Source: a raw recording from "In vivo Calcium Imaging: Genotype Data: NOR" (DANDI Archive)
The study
Male mice of an HIV-1 Tat transgenic line, a model of how this viral protein affects the brain, are imaged with a head-mounted one-photon miniscope (nVista). Neuronal calcium activity is compared between Tat(+) mice and Tat(-) controls, without drug treatment, in sessions labelled novel object recognition.

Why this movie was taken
It is one recording of many in that genotype comparison, here a Tat(+) male (Animal#8, 86 days old). The excerpt starts about 7 min into the recording and was not chosen for what it shows. Left: fluorescence at fixed contrast. Right: the same field as dF/F with diffuse background removed, from each pixel's 35th percentile in the clip (black) to +7.2% (white); a neuron shows as a bright spot when its calcium rises. Vessel and lens edges can flicker with movement. Pixels are binned 3x3, rigid motion is corrected, and three raw frames (about 10 per s) are averaged per frame: 200 frames, about 0.3 s apart, 0 to 59.64 s. Brain region, indicator, spatial scale and object-contact times are not given, so activity cannot be tied to behaviour. The picture may be rotated or mirrored.

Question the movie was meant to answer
Which places in the field show calcium changes during this minute, when, for how long, and are any of them coordinated?

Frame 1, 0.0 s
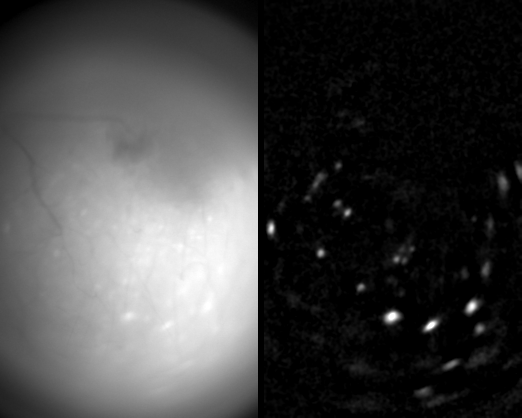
Neurons in the brain of a freely moving Tat(+) mouse are being read out through a calcium indicator. When a neuron fires, voltage-gated channels admit calcium, the indicator brightens within a fraction of a second, and pumps, exchangers and buffering then bring calcium down over about a second or more, so each flash is a slow, smoothed trace of a spike burst. In other work, Tat disturbs neuronal calcium, partly by enhancing NMDA-receptor currents; this single animal, without a Tat(-) partner, cannot test that. The minute can show which cells are active, for how long, and whether they act together.

At the start, a sparse subset is already above its own low level. Three cells in the lower field are strongest and stand out even in raw fluorescence, with another at the far left edge; weaker spots include a pair at upper left and a tight central cluster, probably several neighbouring somata. Their rises began before the excerpt, so shared onset cannot be judged. The stretched spots near the rim are probably cells distorted by the lens. The upper field, beyond the vessel and dark patch, is silent, though poor expression or focus there could explain this as well as inactivity.

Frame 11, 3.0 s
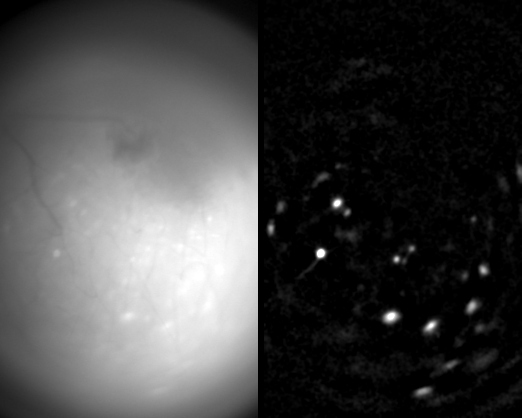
Two neurons on the left side of the field fire up nearly together, while the rest of the field is mixed, some cells rising and others declining. The upper member of the upper-left pair begins brightening around 0.9 s, the isolated left cell around 1.5 s, and both keep climbing to 3.0 s. A rise this long suggests calcium building up over repeated spikes rather than one brief burst. The pair's other member stays dim, so the activity is cell-specific; one shared rise is too little to show coupling or common input.

From about 2.1 s, the left cell also reveals a thin process, so calcium has risen in a neurite, probably a dendrite invaded by back-propagating spikes. Its later appearance may only mean that its weaker signal took longer to exceed background.

One cell of the central cluster rises too, but peaks by about 1.8 s and is falling again, and a stretched cell at the bottom rim and a cell near the right edge brighten more slowly. Two of the three lower cells hold, probably through continued firing or slow calcium clearance, while the rightmost has lost about a third of its signal. The left-edge cell and a small cell above the lower group fade: turnover without a field-wide event.

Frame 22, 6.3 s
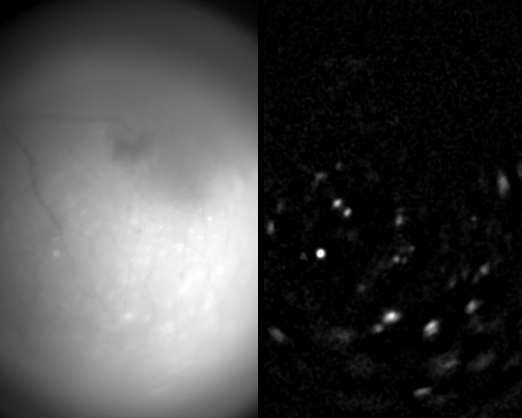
Activity passes from cell to cell with staggered onsets. The lower member of the upper-left pair, dim at 3.0 s, rises by 3.6 to 4.2 s as its partner starts to decline, and both are fading by 6.3 s. The second cell thus joined late, which could reflect shared input or chance; optical spill-over would not give it a separate time course.

The isolated left neuron still reaches the display ceiling, but its raw fluorescence peaks near 3.6 s and has lost about a third of the rise by 6.3 s, so its firing has slowed. Its process peaks at about the same time yet drops to half within about 1.5 s and is almost gone by 5.7 s. Because the process loses its own signal proportionally faster than the soma, calcium probably clears faster from a thin neurite, with its high surface-to-volume ratio, or spikes invade it less as firing slows.

The central cluster and right-hand cell decay over seconds, and the lower three lose roughly a quarter of their signal. A stretched cell at the upper right rises from about 4.2 s; others appear around 5.1 to 6.3 s beside the leftmost lower cell, above the central cluster and at the lower-left rim. These scattered onsets show no population-wide burst.

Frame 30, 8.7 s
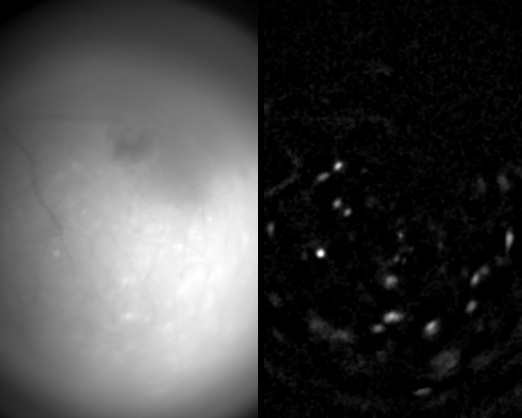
A new set of neurons comes on one after another while earlier ones decline, so the active subset keeps turning over. A cell left of and just below the dark patch climbs from about 6.6 to 8.7 s, and its neighbour, only a faint smear before, becomes a distinct spot by 8.4 s. A soma between the central cluster and the lower group starts near 7.5 s, about when a cell at the right edge does, and both are still climbing. Their distance apart argues against spill-over, but one near-match could be chance.

On the right, one member of an adjacent pair fades as the other rises, again pointing to cell-specific firing. The cell above the central cluster is nearly gone after about 2 s, consistent with a short burst, whereas the lower cells decline slowly. The isolated left neuron looks steady only because it remains at the display ceiling; its raw fluorescence keeps falling, to about half its earlier peak by 8.7 s, a slow decline that fits waning spikes or slow calcium clearance.

Vessel outlines show faintly at 8.7 s, but the tissue does not shift measurably and these rises began earlier and built gradually, so movement does not explain them.

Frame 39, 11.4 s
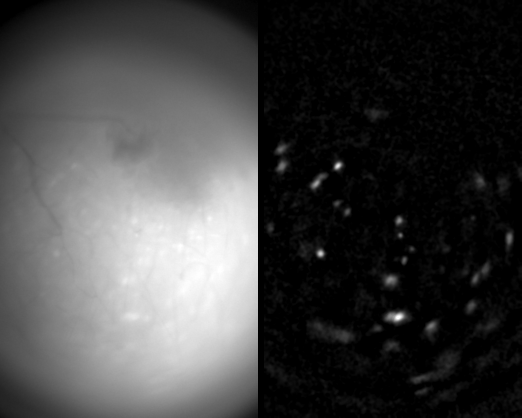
Calcium rises now appear beside cells that were already active, so some elongated signals probably contain two neurons. The right half of the large lower spot climbs from about 8.7 s to the display ceiling by 11.4 s, while its left half keeps declining. What earlier notes treated as one cell is therefore probably two adjacent somata, or one cell with unevenly active compartments. Similarly, the smear beside the cell left of the dark patch extends away from it from 9.6 s, and its far end becomes brightest. Nearby spots hold their places, which argues against tissue shift.

The soma just above the central cluster, active near 6.6 s, fires again: it climbs from about 9.3 s and peaks near 10.8 s. Another well to the cluster's right brightens only briefly, probably a short burst. The isolated left neuron now drops below the display ceiling, continuing its slow decline. Two spots at the upper-left edge strengthen, the lower from about 9.3 s and the upper from 10.2 s. They lie beside a vessel, but the vessel itself does not move measurably, so they are probably neurons. Onsets remain staggered, though several cluster near 9.6 s.

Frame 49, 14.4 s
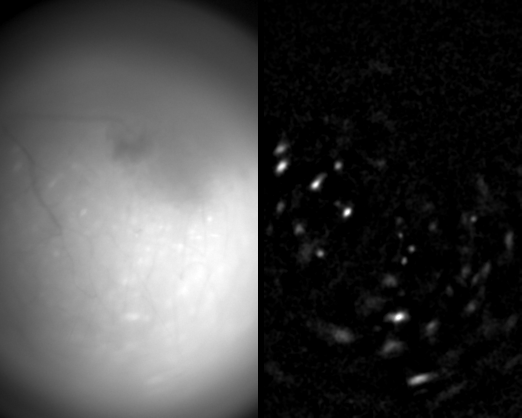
Firing continues to shift between neighbouring cells. The lower member of the upper-left pair, dim through 12.9 s, begins rising by about 13.5 s and jumps to the display ceiling by 14.4 s, bright enough to show in raw fluorescence. Its partner stays dim, so this second activation weakens the idea that the two are tightly coupled. The steep rise suggests a concentrated spike burst, much as in this cell's first event near 3 to 4 s.

The far end of the smear left of the dark patch reaches the ceiling as its neighbour declines, supporting separate neurons. At the upper-left edge, the lower spot climbs steadily to about 14 s, while the upper fades by 12.9 s and returns stronger by 14.4 s; these different courses point to two neurons firing independently.

A soma to the right of the central cluster peaks near 12.9 s as the one above it fades. A lens-stretched cell at the bottom rim, which has been climbing since about 9 s, keeps strengthening, while the isolated left neuron keeps declining. There is still no population-wide event.

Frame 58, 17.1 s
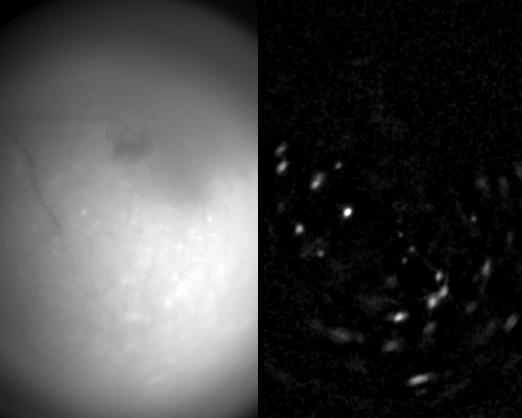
A compact group of neurons to the right of the lower cells now becomes active almost together, the clearest local co-activation so far. Two adjoining spots begin near 15.0 s and a third just above near 15.3 to 15.6 s, and all three climb through 17.1 s, with the lowest also showing in raw fluorescence. Faint threads extend from the group by 16.5 to 17.1 s, probably calcium-filled neurites. The spots could be neighbouring cells sharing input or connections, or partly compartments of one neuron; overlapping light could exaggerate their synchrony, and with so many staggered onsets one such match could also be chance.

The lower member of the upper-left pair stays at the display ceiling, although its raw fluorescence peaks near 15.6 s and has fallen by about a fifth by 17.1 s. By 15.0 s a thin process reaches down and left from it, probably a dendrite invaded by spikes. The process has largely faded by 16.8 s, proportionally faster than the soma, repeating the earlier neurite pattern. A soma farther left peaks around 15.3 to 15.6 s, then declines, while the right half of the large lower spot dims. Activity remains local, not field-wide.

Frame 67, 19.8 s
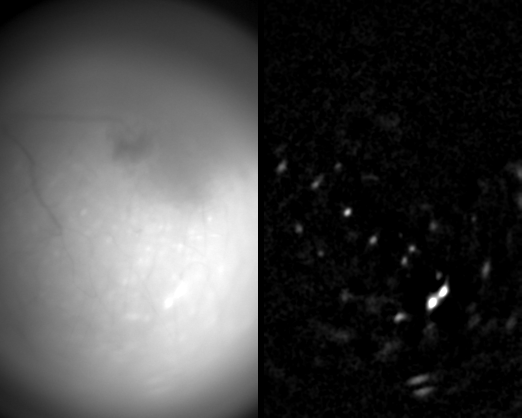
The co-active group right of the lower cells splits, with two neurons driven harder while the third drops out. The adjoining pair keeps climbing, the lower spot slightly ahead at 18.0 s, and both reach the display ceiling by about 18.6 s and stay there, brightening raw fluorescence too. Sustained firing probably outpaces calcium clearance. The spot above them fades from about 18.0 s and is dim by 19.8 s, so it is probably a separate neuron that shared only the onset. The pair's matching course fits common input, coupling or two parts of one cell, and saturation now hides any differences. A thin process running up from the pair shortens to a stub by 19.8 s while the somata stay bright.

Elsewhere turnover continues. The lower member of the upper-left pair and the cells farther left decline. A soma between that pair and the central cluster begins near 18.0 s and climbs, another above the cluster follows faintly, and a second stretched cell at the bottom rim, last active near 3 s, has been rising again since about 16.5 s beside its waning neighbour.

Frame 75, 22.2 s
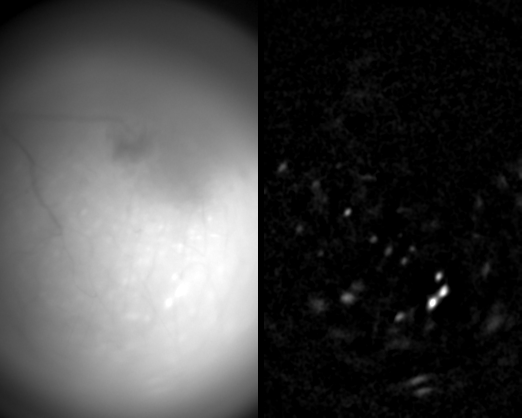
The third neuron of the group right of the lower cells fires again while its two partners begin to wane. Dimmest at 19.8 s, it climbs from 20.1 s to a peak near 21.6 s, then slips slightly. This second rise, while the pair's saturated area only shrinks, strengthens the case for a separate neuron whose shared onset near 15 s was only occasional. The lower cell of the pair still reaches the display ceiling, and the upper one is leaving it from about 21 s, so firing has probably slowed and calcium clearance is catching up.

In the lower left, a broad, soft-edged signal builds from about 18.9 s to a peak near 21.9 s, with a neighbour to its left rising from about 21 s and another above right emerging at 21.9 to 22.2 s. These are probably out-of-focus somata; their staggered onsets give little sign of shared input, and neuropil or scattered light could contribute.

A small soma left of the central cluster emerges at 21.9 to 22.2 s, while the upper-left cell, the soma below right of it and the cluster itself decline. Activity is still handed over locally, without a field-wide burst.

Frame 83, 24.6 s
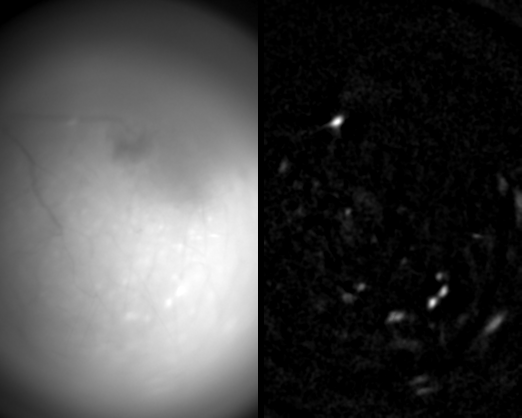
A neuron near the horizontal vessel, left of the dark patch, switches from weak to intense firing. A faint signal rises by 22.8 s and sags by 23.4 s, then climbs again so that by 24.3 s the soma is near the display ceiling and shows in raw fluorescence, so vessel flicker is unlikely. This two-step course suggests a few spikes followed by a strong burst. Thin processes extend left and downward by 24.3 s, probably dendrites invaded by spikes; the downward one has shortened by 24.6 s while the soma stays bright. Cells near this vessel are therefore labelled and in focus, and were simply quiet before.

Right of the lower cells, all three neurons decline, consistent with slower firing. The left half of the large lower spot brightens from about 23.1 s, supporting two independently active cells there. A lens-stretched cell at the lower right, rising since about 21.9 s, peaks near 23.7 s, while the central cluster fades. Turnover remains local.

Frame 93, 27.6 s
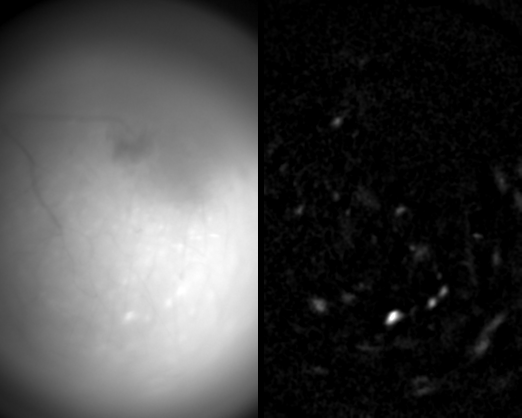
The neuron beside the horizontal vessel now shows the aftermath of an intense burst: firing has probably slowed or stopped, leaving pumps and exchangers to clear its calcium. Its processes are lost by about 25.5 s, while the soma dims progressively to a weak spot by 27.6 s. Thin neurites again lose signal before the cell body.

The left half of the large lower spot does the opposite, climbing over about 3 s to the display ceiling and brightening in raw fluorescence while its right side fades. This reverses the pattern near 11 s and strengthens the case for two neurons. Such a slow rise probably reflects repeated spiking.

In the lower left, the leftmost of the soft-edged cells emerges by 26.7 s as its neighbours weaken, arguing against one shared scattered signal. A soma below the dark patch appears by 27.0 s, while the three-cell group keeps declining. At the lower-right rim, the elongated signal strengthens at its lower end as its upper end fades, so it may contain two cells. Activity remains staggered and local.

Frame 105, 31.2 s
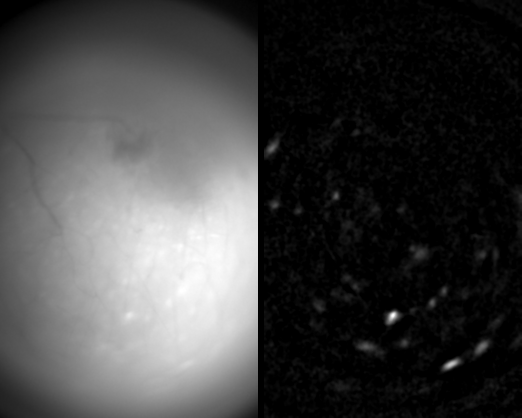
Several neurons around the lower rim start firing over about 2 s. A stretched cell at the lower-right rim emerges by 28.2 to 28.8 s and climbs to near the display ceiling by 31.2 s, with a faint raw-fluorescence streak. The lower part of its elongated neighbour weakens, then brightens again from about 30.6 s while the upper end stays dim, which supports separate cells. Below the large lower spot, one soma appears by 29.4 s and peaks near 30.0 s, while an elongated signal to its left builds more slowly from 28.2 s. These nearby onsets may share input, but their different courses argue against one synchronous burst.

In the central cluster, a small soma peaks near 28.2 to 28.8 s and fades as a broader neighbour grows. The large lower neuron remains bright but shrinks slightly, so its firing has probably slowed. At the upper-left edge, a signal strengthens irregularly to 31.2 s; it lies along a vessel, so some movement contribution remains possible. The neuron beside the horizontal vessel is almost back to baseline.

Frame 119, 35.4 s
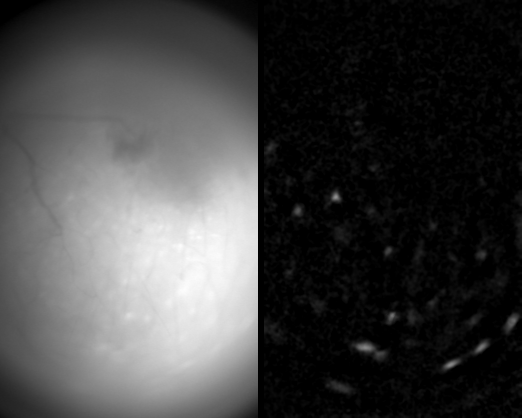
Firing winds down in the large lower neuron, whose calcium falls from the display ceiling to a modest signal over about 4 s. This gradual decline suggests slowing spikes rather than an abrupt stop. By 33.9 s its dimming signal shows two lobes, again consistent with two adjacent cells.

Around the lower rim, activity is passed on rather than shared. A bottom-rim cell strengthens from about 33.3 s, and another farther up the right rim appears by 34.8 s and brightens as its two lower neighbours weaken. The elongated signal below the large neuron gains a right-hand extension, probably another soma. Two cells inside the right rim appear near 32.7 s and fade by 35.4 s, the rounder one first.

A small soma left of the central cluster appears at 33.9 s while the cluster's broad signal fades. In the upper left, one soma climbs over several seconds; a second, close to the oblique vessel, brightens sharply by 35.4 s, so a movement contribution remains possible. No field-wide event occurs.

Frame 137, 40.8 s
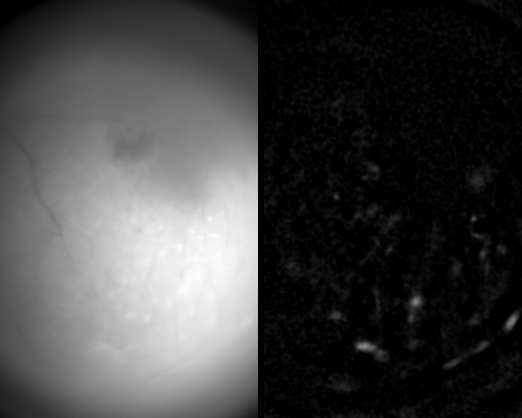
Firing to the right of the large lower neuron moves between close neighbours. One soma is clear by 36.3 s as the large neuron's remaining signal fades, and its signal lengthens upward by 39.9 s. By 40.8 s a spot just above is the brightest and the original weakens. Two neighbouring cells active in turn is likely; they lie between the large neuron and the earlier three-cell group, about two cell widths from its lowest member, so they are probably additional cells. Calcium spreading along one cell's process would look similar.

Below the dark patch, an elongated cell rises from 36.3 s, its left neighbour follows by 38.1 s, and both are nearly gone by 40.8 s. Near the right edge, one soma peaks around 37.2 to 38.1 s; as it wanes, another to its left reappears by 39.0 s.

The two bright upper-left somata decay at different rates. The paired signal below the large neuron persists, suggesting continued firing, whereas the right-rim cell peaks near 38.1 s and has lost about a third by 40.8 s. Hooked threads at the right build gradually from about 38 s without any measurable tissue shift, so they may be calcium-filled processes or slowly refocusing vessel edges; I would not call them a coordinated event.

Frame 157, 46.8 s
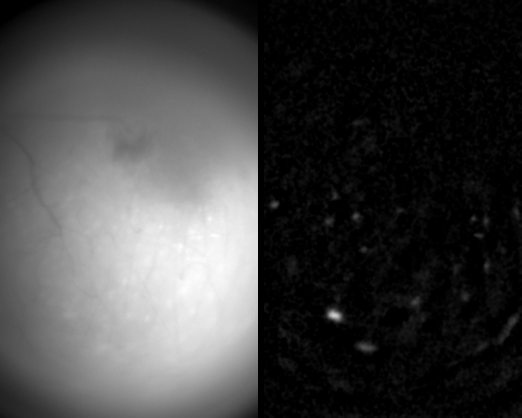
Firing passes to a soma left of the large lower neuron. Its calcium begins to rise near 39 to 40 s, is still faint at 40.8 s, and climbs steadily through 46.8 s, when its centre nears the display ceiling. A rise lasting more than 6 s, and not yet finished, suggests repeated spikes adding calcium faster than it is cleared. The large neuron, in contrast, has lost its raw-fluorescence spot and sits at or below its own reference, so it is probably quiet, though a focus change could contribute.

A left-edge cell gives a short event: visible by 43.8 s, brightest near 44.4 s and dim by 46.8 s, consistent with a brief burst. It loses half its signal in about 1.5 s, so calcium and indicator can clear this fast here, and the slower declines elsewhere probably include continuing spikes. Below the dark patch, a spot peaks near 42.9 s at the upper end of a long streak; a soma with its dendrite is possible, but the streak resembles a vessel edge.

The cells right of and below the large neuron fade at different rates, as do those at the right rim. Two upper-left somata brighten together around 42.9 to 43.8 s, then decline as a neighbour emerges. Overall activity thins, without a population burst.

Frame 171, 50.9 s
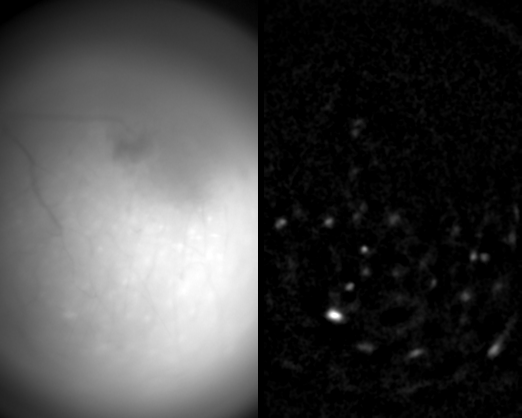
Activity recovers from the thinning at 46.8 s as scattered neurons are recruited over about 3 s, some starting close together but without one shared onset. The soma left of the large lower neuron stays at the display ceiling while its raw fluorescence keeps climbing, by about a third since 46.8 s, so it is still firing. A small neighbour above right of it appears by 48.9 s and peaks near 50.0 s; its later, separate course suggests a second cell rather than spill-over.

Farther up, a small soma climbs from 46.8 to 48.3 s and holds, while an upper-left soma peaks near 48.3 s and slowly declines. A cell inside the right rim peaks slightly earlier, around 47.7 to 48.0 s, and a bottom-rim cell emerges by 48.9 s. At the left edge, one soma fades as another just below it brightens to a peak near 50.0 s.

Near the right edge, two adjacent somata are both clear by 50.9 s. The left one fires briefly near 49.2 s and again from 50.6 s, while the right one climbs steadily in between, so their courses differ and shared input is doubtful. The lower-right streak gains a bright lower end by 50.3 s, probably a lens-stretched cell.

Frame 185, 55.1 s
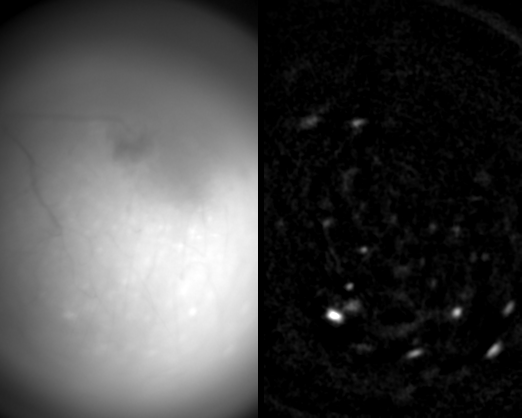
Two neurons at the lower rim are active together: the bottom-rim cell and the lower-right cell both strengthen, peak around 52.4 to 53.0 s and decline. Their courses are not matched, however. The lower-right cell has climbed steadily since about 48.6 s, while the bottom-rim cell paused and rose again only from about 50.9 s, so the near-coincident peaks are weak evidence for shared input. The lower-right cell's tail disappears while its body stays bright, consistent with a neurite clearing first or with a fading vessel edge.

As they wane, a soma inside the right rim emerges by 53.0 s and climbs to show in raw fluorescence by 55.1 s, while a right-rim neighbour strengthens. The adjacent pair farther up fades, its left member having briefly led.

The soma left of the large lower neuron stays at the display ceiling, and its raw fluorescence still rises slowly. Its small neighbour peaks near 52.4 s, whereas a broader one builds more gradually through 55.1 s, suggesting separate cells.

Two signals along the horizontal vessel may be neuronal; one begins by 52.4 s, but the other sharpens at 54.5 s as rim and vessel edges appear, so movement could contribute.

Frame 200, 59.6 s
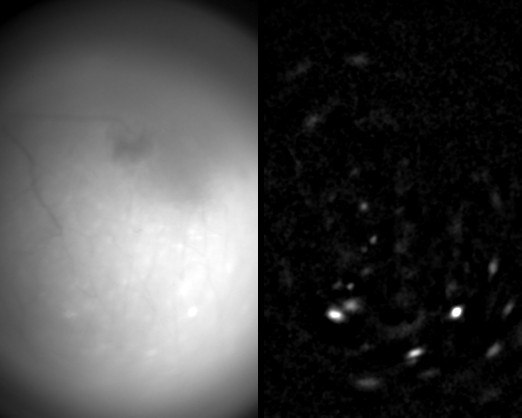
The minute ends as it ran, with sparse, staggered firing. The soma inside the right rim is driven hardest: its calcium reaches the display ceiling by about 56.5 s and holds there with a stronger raw-fluorescence spot, probably reflecting sustained spiking. The bottom-rim cell dims to about 57.2 s, then climbs again, peaking near 59 s, while the lower-right cell, which had peaked alongside it near 53 s, keeps fading. The overlap was therefore not repeated.

Two stretched cells farther down the bottom rim become visible by 56.6 to 57.5 s, a possible local co-activation. A small soma left of the central cluster fades as its neighbour peaks near 58.1 s, and another right-rim cell appears by 59.6 s. The soma left of the large lower neuron stops rising near 57 s and its raw fluorescence falls by 59.6 s, so its firing is probably slowing.

Two faint signals above the horizontal vessel last from about 57 s to the end and are probably neurons, though the lens rim sharpens in the same seconds, so a slight movement could contribute. Across the minute, brief local overlaps occurred, but no population-wide burst.

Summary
Spiking admits calcium into neurons, the indicator brightens, and pumps, exchangers and buffers restore the low level over seconds, so each signal is a smoothed record of firing. Over this minute, a sparse, changing subset of neurons was active. Three lower cells were already high at 0 s. An isolated left neuron began rising by 1.5 s, peaked near 3.6 s and then declined slowly, while the right half of the large lower signal reached the display ceiling by 11.4 s. Three neighbours right of it rose together near 15 s, then diverged. A neuron beside the horizontal vessel burst at about 24 s and was nearly back to baseline by 31 s. The left half of the large lower signal peaked near 28.5 s, then faded. Activity shifted to the lower rim around 28 to 35 s, thinned near 47 s and recovered by 51 s. A soma left of the large neuron climbed from about 39 s to near 57 s, and one inside the right rim was at the display ceiling from about 56.5 s.

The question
Partly answered. Calcium changes occurred mainly in the lower and left field and along the right and lower rims, with few above the horizontal vessel. They lasted from about 2 s to more than 10 s; a typical signal took about 4.5 s to lose half its peak. The frames at 0, 11.4, 24.6, 40.8 and 59.6 s show different active sets. Coordination was local and brief at most. The three-cell group near 15 s is the best case; the two lower-rim cells that peaked near 53 s had started about 2 s apart. Onsets bunched no more, across the field or among close neighbours, than when each cell's timing was shuffled, so even the local matches could be chance, and no population-wide burst was seen. Saturation, overlapping light, occasional slight movement near the end and a reference drawn from the clip itself, which can hide steadily active cells, limit durations and cell counts. Neither a Tat effect nor a behavioural link can be tested.

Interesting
1. Thin processes lost signal before their somata (4.2 to 5.7, 15.0 to 16.8 and 24.3 to 25.5 s). In the isolated left neuron, the process fell to half its own peak within about 1.5 s and the soma only after about 5 s, so dimness alone does not explain the order. Neurites may clear calcium faster, or back-propagating spikes may weaken. Confidence is moderate to high for the order, low for the cause. Two-photon imaging of soma and dendrite during evoked spikes would test this.

2. Close neighbours fired together, then separately. The three-cell group split by 19.8 s, and the halves of the large lower signal peaked near 13.5 and 28.5 s. Neighbours may share input only intermittently. Confidence is moderate that they are separate cells, low for shared input. Signal demixing and longer recordings would test it.

3. Some somata stayed bright for over 10 s, including the one left of the large neuron, whose signal kept rising until about 57 s, which favours sustained firing there. Two cells halved in about 1.5 s, so the slow declines of others probably include continued spikes, though clearance may differ between cells. Confidence is high for the long signals, moderate for continued firing. Slow declines are not special to this genotype: in three Tat(-) recordings of the same dataset the typical half-decay was about 1.2, 2.1 and 6.9 s. Simultaneous electrical recording would separate firing from clearance, and many more animals would be needed to compare genotypes.

